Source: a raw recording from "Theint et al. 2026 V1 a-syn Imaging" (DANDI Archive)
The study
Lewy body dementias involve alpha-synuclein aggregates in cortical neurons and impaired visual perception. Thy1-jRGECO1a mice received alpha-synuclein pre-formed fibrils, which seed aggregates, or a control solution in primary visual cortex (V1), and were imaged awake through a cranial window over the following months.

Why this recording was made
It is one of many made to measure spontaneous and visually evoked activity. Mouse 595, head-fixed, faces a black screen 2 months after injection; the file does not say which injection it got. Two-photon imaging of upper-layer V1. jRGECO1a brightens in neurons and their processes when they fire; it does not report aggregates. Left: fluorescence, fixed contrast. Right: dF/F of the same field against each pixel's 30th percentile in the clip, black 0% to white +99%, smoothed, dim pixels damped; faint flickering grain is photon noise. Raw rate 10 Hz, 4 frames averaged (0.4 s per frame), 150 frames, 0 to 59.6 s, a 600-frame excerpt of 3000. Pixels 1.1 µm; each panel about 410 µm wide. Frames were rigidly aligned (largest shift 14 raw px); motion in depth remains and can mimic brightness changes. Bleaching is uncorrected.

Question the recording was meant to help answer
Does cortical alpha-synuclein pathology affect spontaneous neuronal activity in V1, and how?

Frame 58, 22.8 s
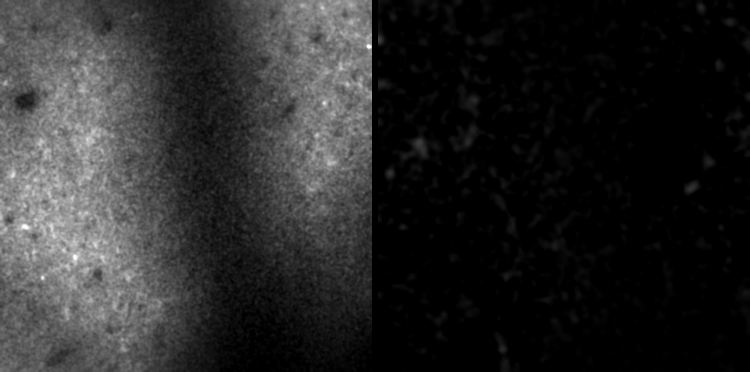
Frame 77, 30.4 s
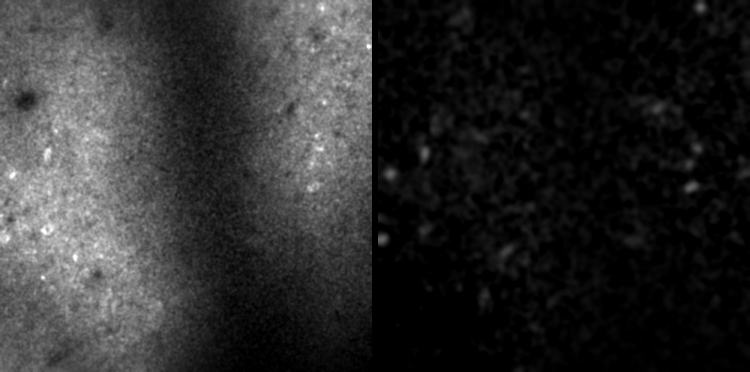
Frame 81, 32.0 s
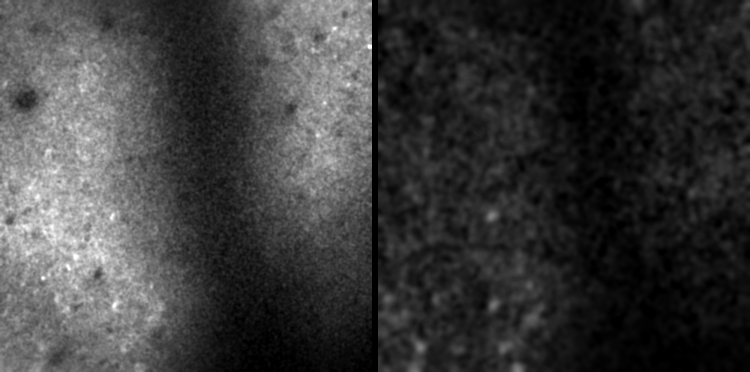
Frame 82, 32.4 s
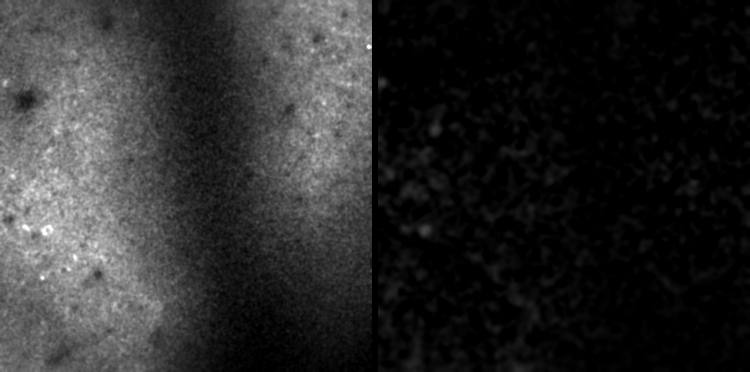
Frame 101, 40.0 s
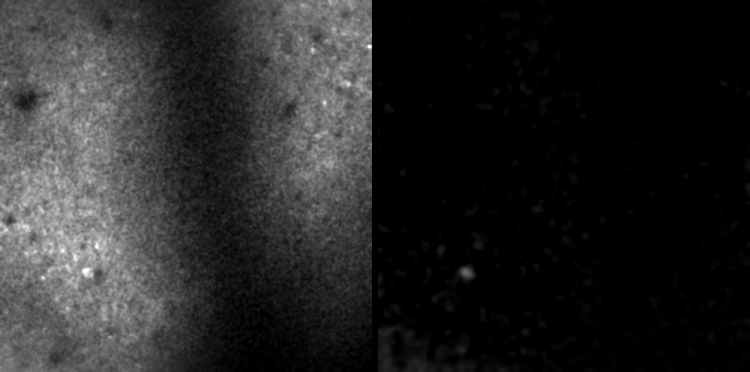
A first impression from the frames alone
What looks like one neuron fires almost alone in two separate network lulls. Seen: the cell that stands out from a silent field at 40.0 s sits beside the same vessel hole, at the same position, as the spot that is brightest in the quiet field at 27.2 s. Neuropil is near or below baseline both times, and vessel holes are sharp and in place. The earlier notes treated 40.0 s as a single event. Known: cortical cells differ in how strongly they follow the population. Inference: this may be a weakly or negatively coupled cell that fires when pooled input falls, through release from inhibition, intrinsic bursting or a private input. If seeded pathology uncouples cells from their network, such cells would be a useful readout. Two events in 60 s could be chance.

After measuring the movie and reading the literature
Same cell, two lulls, but not lull-specific
One mouse visual-cortex neuron did light up nearly alone in two dim, quiet moments, but the same neuron also lit up when surrounding activity was higher, once here and once in a related recording, so chance explains the two lulls best.

The claim's own tests come first: the full 3000-frame trace and the fibril-control comparison could not be run, and the test for firing during neuropil rises came out against it.

The first reader saw a cell beside a vessel hole glow almost alone in two dark frames, 27.2 s and 40.0 s, and wondered if it fires when the network falls silent. The sighting holds. Both spots are one ring-shaped soma, matching as patches (r 0.92), about 10 and 12 robust standard deviations above baseline and still 5.9 and 7.4 without neuropil subtraction. Global neuropil is at ranks 0.04 and 0.03 of 110 stable frames, though near the cell only at 0.17 and 0.16. 'Alone' is threshold-dependent: at z 5 each frame has two spots, and 55% of frames have two or fewer.

The interpretation fails. An equal event of the same soma came at 12.0-12.4 s (z 10.5), with neuropil at ranks 0.74 and 0.91. In the same mouse's gratings movie of the same month, the matched soma has one clear event, at rank 0.98, perhaps stimulus-driven since grating times are unknown. So 2 of 4 clear events are in lulls and 2 are not; their mean rank, 0.45, is ordinary (p 0.36).

Some measurements lean the other way. Two of three events in the dimmest tenth has p 0.027 for this cell alone, 0.049 with the gratings event, but the chance that some detected cell does so is 0.11-0.33. With full neuropil subtraction the trace correlates negatively with neuropil (r -0.22 in both clips). That is largely made by the subtraction: at coefficient 0.7 it is -0.05 and +0.34, at the regressed coefficient -0.08 and +0.07.

Could processing make it? Four-frame averaging and the dF/F display did not create the spots, which are in the fluorescence. The 30th-percentile baseline, shown black at 0%, exaggerates the darkness around them, and a 60 s excerpt leaves too few events. The lulls may be partly optical: the vessel shadow dims with the tissue (r 0.93) and static contrast drops.

One of four other movies also has a cell with two lull events, and it fires four more times at higher neuropil. Cells weakly tied to the population are known (PMC13171287). A striatal fibril study found pairwise correlation unchanged at rest and raised during whisking (PMC8643497). The source paper could not be opened and this mouse's treatment is not given, so nothing here bears on synuclein. Mechanism is untested, and nothing new remains.

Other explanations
1. A truly weakly or negatively coupled neuron of an ordinary kind ('soloist'): about 8%. For: p 0.027 alone, 0.055 for four-event mean rank. Against: the negative r vanishes with any neuropil coefficient below 1; events at ranks 0.74 and 0.98. Weak (near-zero) coupling is compatible with chance timing.
2. Lull-triggered firing by release from inhibition, or pathology-driven uncoupling: about 2%. For: nothing specific; injection unknown. Against: no event of this cell in nine of the eleven dimmest frames, events in rises.
3. The lulls are partly optical (depth motion or brightness): 30-40% as a contributor, compatible with chance timing. For: the vessel shadow dims too (-3.3%, -6.0%), shadow-left correlation 0.93; static contrast falls to 0.885 and 0.937 of its mean and follows brightness at r 0.82. Against: in-plane residual is small and image correlation stays 0.82. Out-of-focus neuropil could also dim the shadow, so undecided.
4. Two somata: rejected, patch correlation 0.92 and 1 px agreement.
5. Noise or display processing made the spots: rejected, ring shape, z 5.9-7.4 in raw soma brightness, no negative-going spot in either frame at z 5.

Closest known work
Nearest opened: PMC13171287 (passages read). Macaque V1/V4 neurons range from strongly coupled choristers to soloists with coupling near 0; coupling relates to ON-OFF population states but explains only about 10-24% of the variance. Same idea of a cell weakly tied to population state; differs in species, electrophysiology, attention task, no synuclein, a measured population rather than one cell. Nothing is left as new here.
PMC8643497 (passages read): striatal fibril injection, layer 2/3 somatosensory cortex of awake mice; raised spontaneous activity, pairwise correlation unchanged in stationary epochs and raised during whisking. Closest for synuclein and coupling, opposite to uncoupling; different injection site, area and indicator.
PMC6450901 (abstract only): rat motor cortex, high and low population-coupled neurons coexist. Same diversity; different area and method.
PMC7224697 (abstract only): population coupling and response variability in Allen Brain Observatory data; no lull-specific cells in the abstract.
PMC4449271, recalled as the Okun 2015 study, could not be opened, so it is not used.

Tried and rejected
Tests that could not be run: the full 3000-frame trace, 10 Hz timing, fibril versus control comparison. Tests that went against my own first reading: I had taken r about -0.2 in both clips as possible weak negative coupling; varying the neuropil coefficient removed it. Two somata and noise or in-plane motion rejected. Frames 111-150 not used. rec_16236072 (same mouse, 3 months) could not be matched to this field (correlation 0.10). Secondary gratings bumps at frames 49 and 104 (z 2.8-3.3) not counted as events; frame 49 is at rank 0.10 and frame 104 at 0.24, so counting them would favour low activity. Vessel-shadow and static-contrast test did not separate lull from optical dimming.

